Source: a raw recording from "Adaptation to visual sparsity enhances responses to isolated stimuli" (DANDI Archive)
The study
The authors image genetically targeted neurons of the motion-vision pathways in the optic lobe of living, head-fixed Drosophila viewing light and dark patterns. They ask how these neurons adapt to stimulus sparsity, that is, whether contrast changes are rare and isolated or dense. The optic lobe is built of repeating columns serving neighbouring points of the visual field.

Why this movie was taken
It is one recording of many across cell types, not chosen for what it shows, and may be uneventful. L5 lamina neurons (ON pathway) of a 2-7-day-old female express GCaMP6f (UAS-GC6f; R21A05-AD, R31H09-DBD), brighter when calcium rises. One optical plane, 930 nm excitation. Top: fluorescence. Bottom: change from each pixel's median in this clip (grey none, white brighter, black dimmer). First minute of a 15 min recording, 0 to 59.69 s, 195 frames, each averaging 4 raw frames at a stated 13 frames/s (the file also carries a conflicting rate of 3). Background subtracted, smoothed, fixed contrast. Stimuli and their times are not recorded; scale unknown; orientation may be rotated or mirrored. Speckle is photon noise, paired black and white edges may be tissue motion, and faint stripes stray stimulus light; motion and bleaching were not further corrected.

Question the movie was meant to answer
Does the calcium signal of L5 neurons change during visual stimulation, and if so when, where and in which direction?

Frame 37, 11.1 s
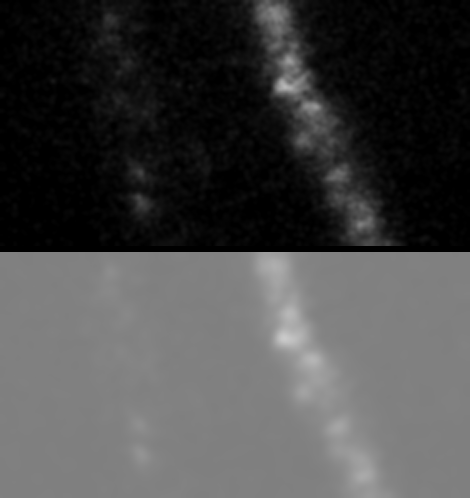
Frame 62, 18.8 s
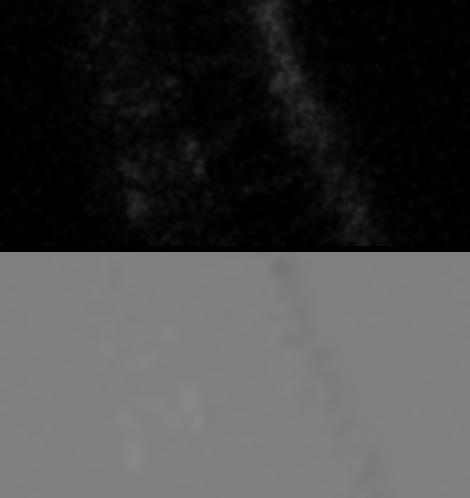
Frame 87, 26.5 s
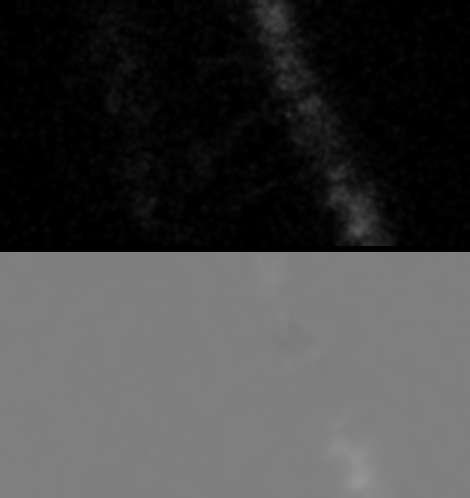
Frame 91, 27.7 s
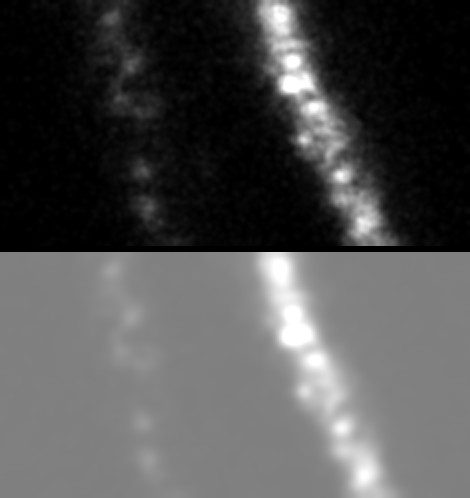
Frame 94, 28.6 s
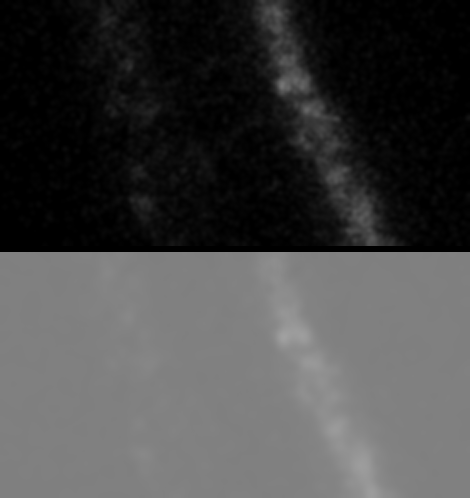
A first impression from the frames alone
An interlayer compartment carries a slow signal that outlasts activity in the terminals. Seen: the patch is nearly absent at strong terminal peaks (10.5, 27.7 s). It is visible after or between them (11.7, 13.5, 18.5-22.2 s, faintly 28.9, 42.2-42.5 and 57.8 s), when the main layer is dim. After the seven-event train it fades over several seconds, whereas terminals clear in about 1 s. Inference: calcium may build up slowly in axon shafts or side branches, or in another labelled cell type with slower dynamics. A slow depth drift is the main rival. It would have to recur after several separate episodes, while the thin process in the same area stays faintly traceable through the decay.

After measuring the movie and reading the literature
A fly vision-neuron spot stays bright after flashes
In one fly, a small spot between two layers of calcium-reporting nerve branches brightened over a train of seven responses and stayed bright for about five seconds after the main layer had gone dark, but it clearly outlasted only two of five episodes and it is not known which cells it belongs to.

Tests that could not be run come first: identity of the cell, a calcium-insensitive second colour, and repetition in another animal. A test that came out against the claim is consistency across episodes: the patch clearly outlasts the main layer in only 2 of 5.

In this L5 recording the main arbor gives seven calcium events from about 4 to 17 s, then four further episodes. The first reader saw a faint patch between the layers that outlives the train. It is there: a two-lobed structure at the end of a thin process crossing the gap. Lobe A's level before the next event rose in 6 of 7 intervals, while the main layer's level at those times fell. It then stood at 173-191 units against 52 at rest for some five seconds after the last event, with the main layer already at rest level by about 19 s. A second spot and the lowest bead share the excess; the uppermost bead, two stalks and two empty fields change by 5-16%.

Later episodes are less convincing. After correcting for sideways shift, lobe A stays up by about 50 units at 56.6 s, 9-12 units after two episodes, and not at all after 27.7 s; and after single events the uppermost bead also keeps a tail. Nor is the patch absent at 10.5 s; it is hidden by display contrast.

Movement is the obvious rival, because the tissue shifts by up to 8 display pixels and the patch follows it (r 0.61). Yet at equal shift lobe A is 181 after the train and 59 at 50-53 s, and the fine texture of main layer and stalks is as similar between post-train and rest as within rest. The shift slope explains about 12 of 130 units. A very local change in depth remains possible. Frame averaging, smoothing and background subtraction could not have made the plateau.

The best reading is therefore a local, slow calcium signal. How it arises is untested. Residual calcium summing over repeated activity is known in fly motor terminals (PMC5818553), but here one time constant does not fit: 15 s through the train, 1.5 s afterwards, and the plateau ends abruptly near 21.5 s. A sustained local drive, an unrecorded stimulus change or another labelled cell would do as well.

The two other L5 clips are too dim to decide: an injected patch of the same relative size was missed. The source paper could not be read; its abstract does not mention this. What is left as new is a site and a plateau in one recording. Interest is modest; the remaining 14 minutes of this recording and sparse labelling with a red co-label would settle it.

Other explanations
1. Tissue movement or focus (about 12% as main cause; certainly contributes, and accounts for roughly half of the weak tails at 39-41 and 47.4 s). For: patch correlates with sideways shift (r 0.61); shift is +4 to +6 px after the train and falls to about +1 at the drop. Against: shift slope 1.9 units/px predicts about 12 of 130 units; matched-shift and texture tests; stalk P2 1.16x. A very local axial change is not excluded without a second colour.
2. Glow from the main layer (under 3%): empty controls are near rest after the train.
3. Another labelled cell type with a slow or sustained response (about 35%): fits the two-cluster geometry and the plateau; not tested.
4. Residual calcium in L5 swellings or side branches (about 30%): fits the build-up; against it, different time constants and abrupt end.
5. Sustained local drive or an unrecorded stimulus change near 21.5 s (about 30%, overlaps 3 and 4): lobes A and B drop at 21.5-21.8 s and the second spot at 20.9 s; main layer silent.

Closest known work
Nearest opened: PMC5818553 (passages): in larval fly motor terminals GCaMP acts as a leaky integrator of residual calcium over repetitive firing, and clearance differs among terminal types imaged side by side. Same: build-up over repeated activity, site-dependent decay. Differs: motor terminals, electrical stimulation. Left as new: only the site (a spot between L5-line layers in the medulla-like field), and the plateau with abrupt end, both in one recording.
PMC10942767 (opened): lamina neuron fates; L4/L5 function 'currently unclear'; the passages returned give no calcium dynamics.
PMC13211874 (opened): C2/C3 contact L5, C2 sharpens Mi1 kinetics; passages returned describe no slow L5 compartment.
Not opened, search abstracts only: PMC7541083 (localised activity in Kenyon cells); PMC7485980 (serotonin and lamina neurons).

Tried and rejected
- Raw frame viewing: confounded by display contrast at peaks.
- Two scripts failed and were rerun (library argument; a check, array edge).
- One leaky integrator as full description: rejected.
- Glow: rejected by empty controls.
- Movement as sole cause of the train signal: rejected by matched shift, rest slope and texture.
- 'Recurs after every episode': rejected, 2 of 5 clear.
- Negative result in other L5 movies: discarded, injected signal not recovered.
- Processing: 4-frame averaging (0.31 s) cannot create a 5 s plateau; background subtraction removes one value per frame and would move the empty controls too; smoothing is spatial. The single optical plane can overlay processes from different cells. The one-minute excerpt contains only one train; 14 minutes were not seen.

